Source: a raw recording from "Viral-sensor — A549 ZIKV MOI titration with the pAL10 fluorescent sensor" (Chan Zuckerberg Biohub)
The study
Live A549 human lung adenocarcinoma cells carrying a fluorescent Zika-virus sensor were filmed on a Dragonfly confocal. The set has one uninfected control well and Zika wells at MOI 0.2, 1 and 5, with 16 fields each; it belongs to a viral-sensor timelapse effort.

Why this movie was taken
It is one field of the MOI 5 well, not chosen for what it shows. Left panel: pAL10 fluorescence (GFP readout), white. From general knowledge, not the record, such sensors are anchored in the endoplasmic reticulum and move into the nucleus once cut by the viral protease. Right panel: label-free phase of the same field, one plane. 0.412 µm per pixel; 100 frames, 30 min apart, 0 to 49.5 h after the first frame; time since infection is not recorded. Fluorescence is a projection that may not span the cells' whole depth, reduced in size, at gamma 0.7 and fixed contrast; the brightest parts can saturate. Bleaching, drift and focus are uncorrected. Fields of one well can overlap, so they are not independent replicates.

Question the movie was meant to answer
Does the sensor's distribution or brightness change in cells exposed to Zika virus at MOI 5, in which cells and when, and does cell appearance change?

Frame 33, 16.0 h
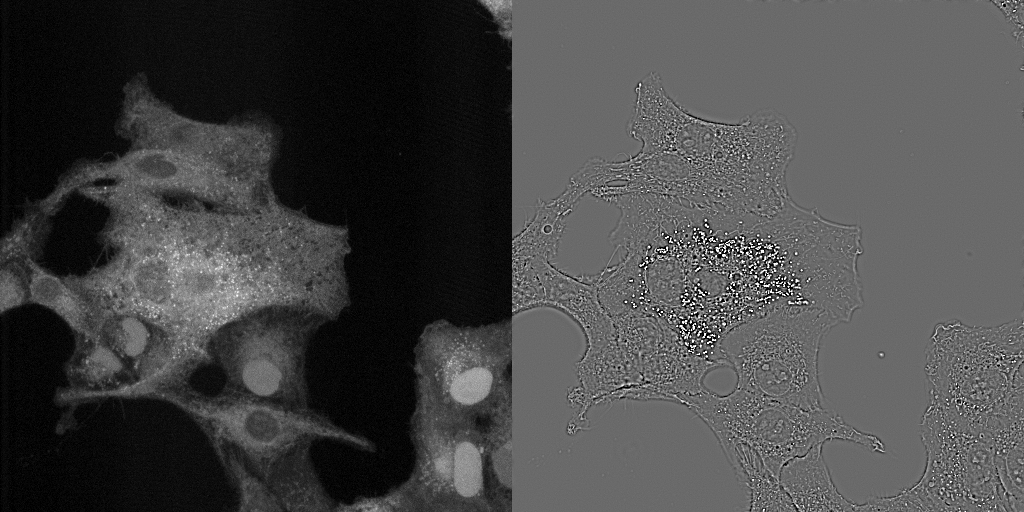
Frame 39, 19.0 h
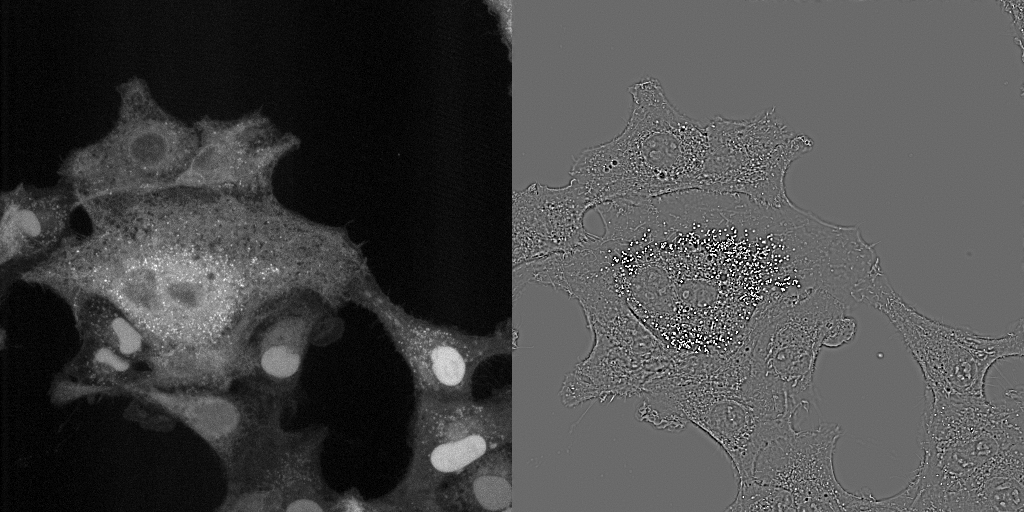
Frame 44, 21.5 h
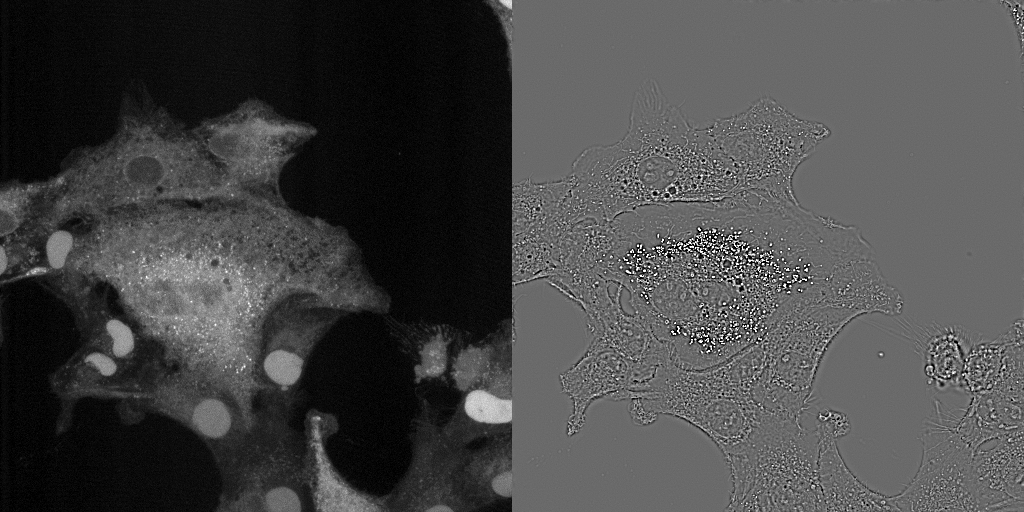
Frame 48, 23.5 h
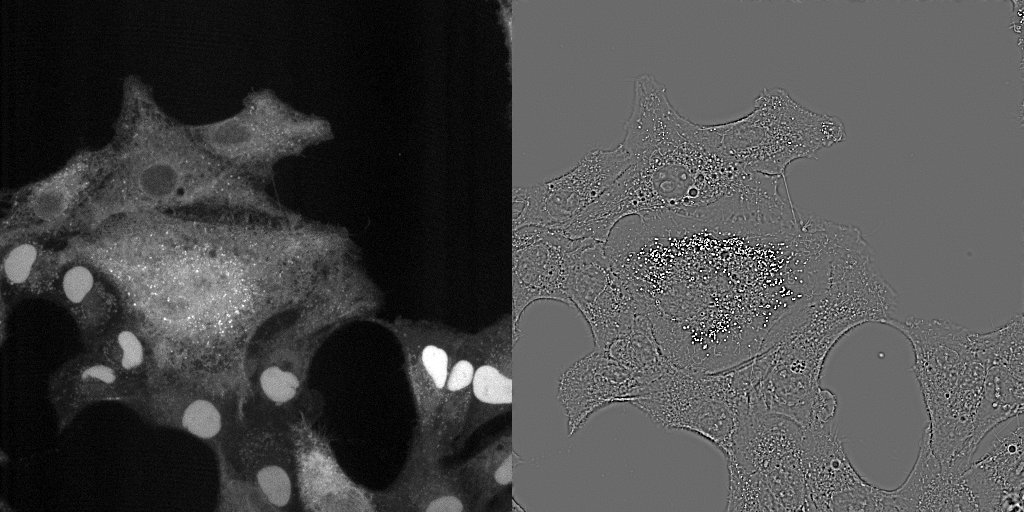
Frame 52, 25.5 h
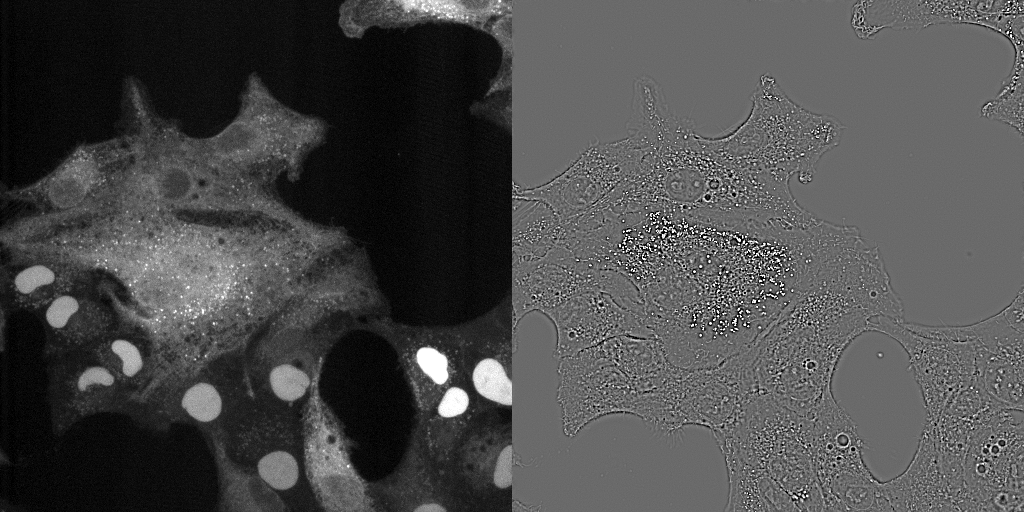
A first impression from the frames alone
The persistently unswitched cells are not seen to divide, while switched cells do. Frames: the large cell is followed for 49.5 h and the upper cells and bright gap cell for many hours; none is seen to divide or fill its nucleus. Four switched cells appear to divide. Knowledge: A549 cells usually divide about once a day, and interferon can be both antiviral and antiproliferative. Inference: a large, flat, non-cycling state may go with resistance to productive cleavage, whether through senescence, polyploidy, interferon response or dilution of protease in a large ER. The surprising part is the direction: the protease reporter marks the cells that keep cycling. The number of cells is very small.

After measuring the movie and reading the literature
Sensor-negative cells in Zika-exposed wells do divide
In this view four cells whose Zika sensor stayed off were not seen dividing while watched, but in two other views of the same well four sensor-off cells did divide and six of their eight daughters stayed off, so staying off does not mean not dividing.

Two tests the claim needs are missing: a division rate for switched and unswitched cells, and a stain showing which cells are infected. What could be tested, whether unswitched cells divide at all, came out against the general claim.

The first reader noted that four cells whose Zika protease sensor stayed out of the nucleus were not seen to divide, while switched cells did. In this field that holds: none of the four was seen dividing while followed, and three switched cells divide clearly at frames 43-46, 60-64 and 84-88; I did not find a fourth. The large binucleate cell keeps dark nuclei, ratio 0.62-0.86, against 7-8 in a switched cell. The gap cell, visible for about 27-30 h, reaches 0.97 and is less certain.

The contrast is weaker than it looks. Before any nucleus fills, three cells divide, at frames 3-4, 16-17 and 22-23. One daughter of the first seems to become the second upper cell, one of the four (by eye). In two other MOI 5 fields, four unswitched mothers were checked dividing late, and six of their eight daughters stayed unswitched. In field_0_4_000001 two divide at frames 52-54 and four daughters end at 0.72-0.84, against 6.4 in a switched neighbour. In field_0_4_002001 one divides at 42-44 and both daughters later switch; another divides at 64-66 and its daughters do not fill by the end. The reader asked whether unswitched cells divide as often as switched ones; I show that they divide, not how often.

These dividers are ordinary in size, so they say nothing about giant cells. One giant binucleate cell in the uninfected well, in view about 40 h, was not seen to divide, so such a cell needs no virus. A second large control cell is rounder and a weak match, and a published A549 study saw polynucleated giants only after drug treatment (PMC6199859). Whether giant cells switch less is open: one was followed.

The nearest work I opened, single-cell RNA-seq of dengue and Zika infection, found no clear early effect of cell-cycle genes and loss of cycle markers in cells rich in dengue RNA (PMC5826272). It agrees with no link at entry, but does not predict the three divisions of switched cells. The archive's record is silent.

Projection can blur a dim nucleus and raise ratios, but does not create cytokinesis. Fields come from one well per condition and may overlap. Cause was not tested; an unswitched cell is not proven uninfected. Nothing new is claimed.

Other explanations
All untested as causes; probabilities overlap. 
1) Unswitched cells divide less often, though not never: about 20%. For: 0 of 4 against 3 divisions in this field after frame 25. Against: 4 late divisions elsewhere; no rates. 
2) Giant or polyploid cells resist infection or cleavage: about 10%. For: one cell unswitched for 49.5 h. Against: n=1, no stain; no size comparison made. 
3) Dilution of protease in a large ER: about 10%. For: bright, punctate ER signal. Against: bright puncta also occur in unswitched dividing cells. The rise in ratio, about 0.6-0.7 to 0.8-0.86, occurs too in ordinary-sized lineages (0.60-0.70 to 0.72-0.84), with dimming cytoplasm, so it does not separate weak cleavage from background or bleaching. 
4) Interferon makes cells both refractory and non-cycling: about 10%. For: A549 make interferon to ZIKV (abstract). Against: unswitched cells still divide at frames 52-54 and 64-66, when many neighbours are switched by eye. 
5) Sensor cleavage marks cycling: under 3%.

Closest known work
Nearest opened: PMC5826272 (passages), single-cell RNA-seq of DENV and ZIKV infection. Same question of cycle state versus virus load; no clear early effect of cell-cycle genes, and late, cells with high DENV are negative for cycle markers. Differs: RNA snapshots, mainly DENV for this point, no division tracking. It does not predict that switched cells go on dividing, which was seen here three times; that is left as a detail and not claimed as new. 
PMC5850402 (passages): ZIKV NS4B-NLS-GFP reporter, including A549 clones, live imaging, no translocation in mock, first at 8-9.5 h, tracking to apoptosis; proposes studying mitosis; the passages read do not compare division of positive and negative cells. 
PMC12336820 (passages): orthoflavivirus protease reporter; cleavage depends on ER subdomain and motif; nothing on division in the passages read. 
PMC6199859 (passages): staurosporine-made giant polynucleated A549 cells, almost non-dividing; no virus, and not in untreated cultures. 
PMC5180086 (abstract only): ZIKV mitotic abnormalities and less proliferation in neural progenitors. 
PMC9640912 (abstract only): DENV protease-release ER reporter.

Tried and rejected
Divisions were searched at 1 h sampling over four other movies and the four infected-field events used were rechecked closely; this finds examples and not rates, and can miss divisions. Rate per cell-hour and cell area were not obtained: overlapping cells merge in masks. The MOI 0.2 movie was not opened. 
Projection and excerpting: the projection overlays neighbours and ER above or below a nucleus, which pushes ratios toward 1 (gap cell, second daughter at 0.93) and can hide a dim nucleus or a boundary; it cannot by itself create rounding followed by two daughters with separate nuclei. The first reader saw a subset of frames, which favours divisions of bright cells and misses dim early ones; that, with the start at frame 25, can have produced part of the contrast. Searches on cell size, bystander interferon and inheritance by daughters gave no direct match.

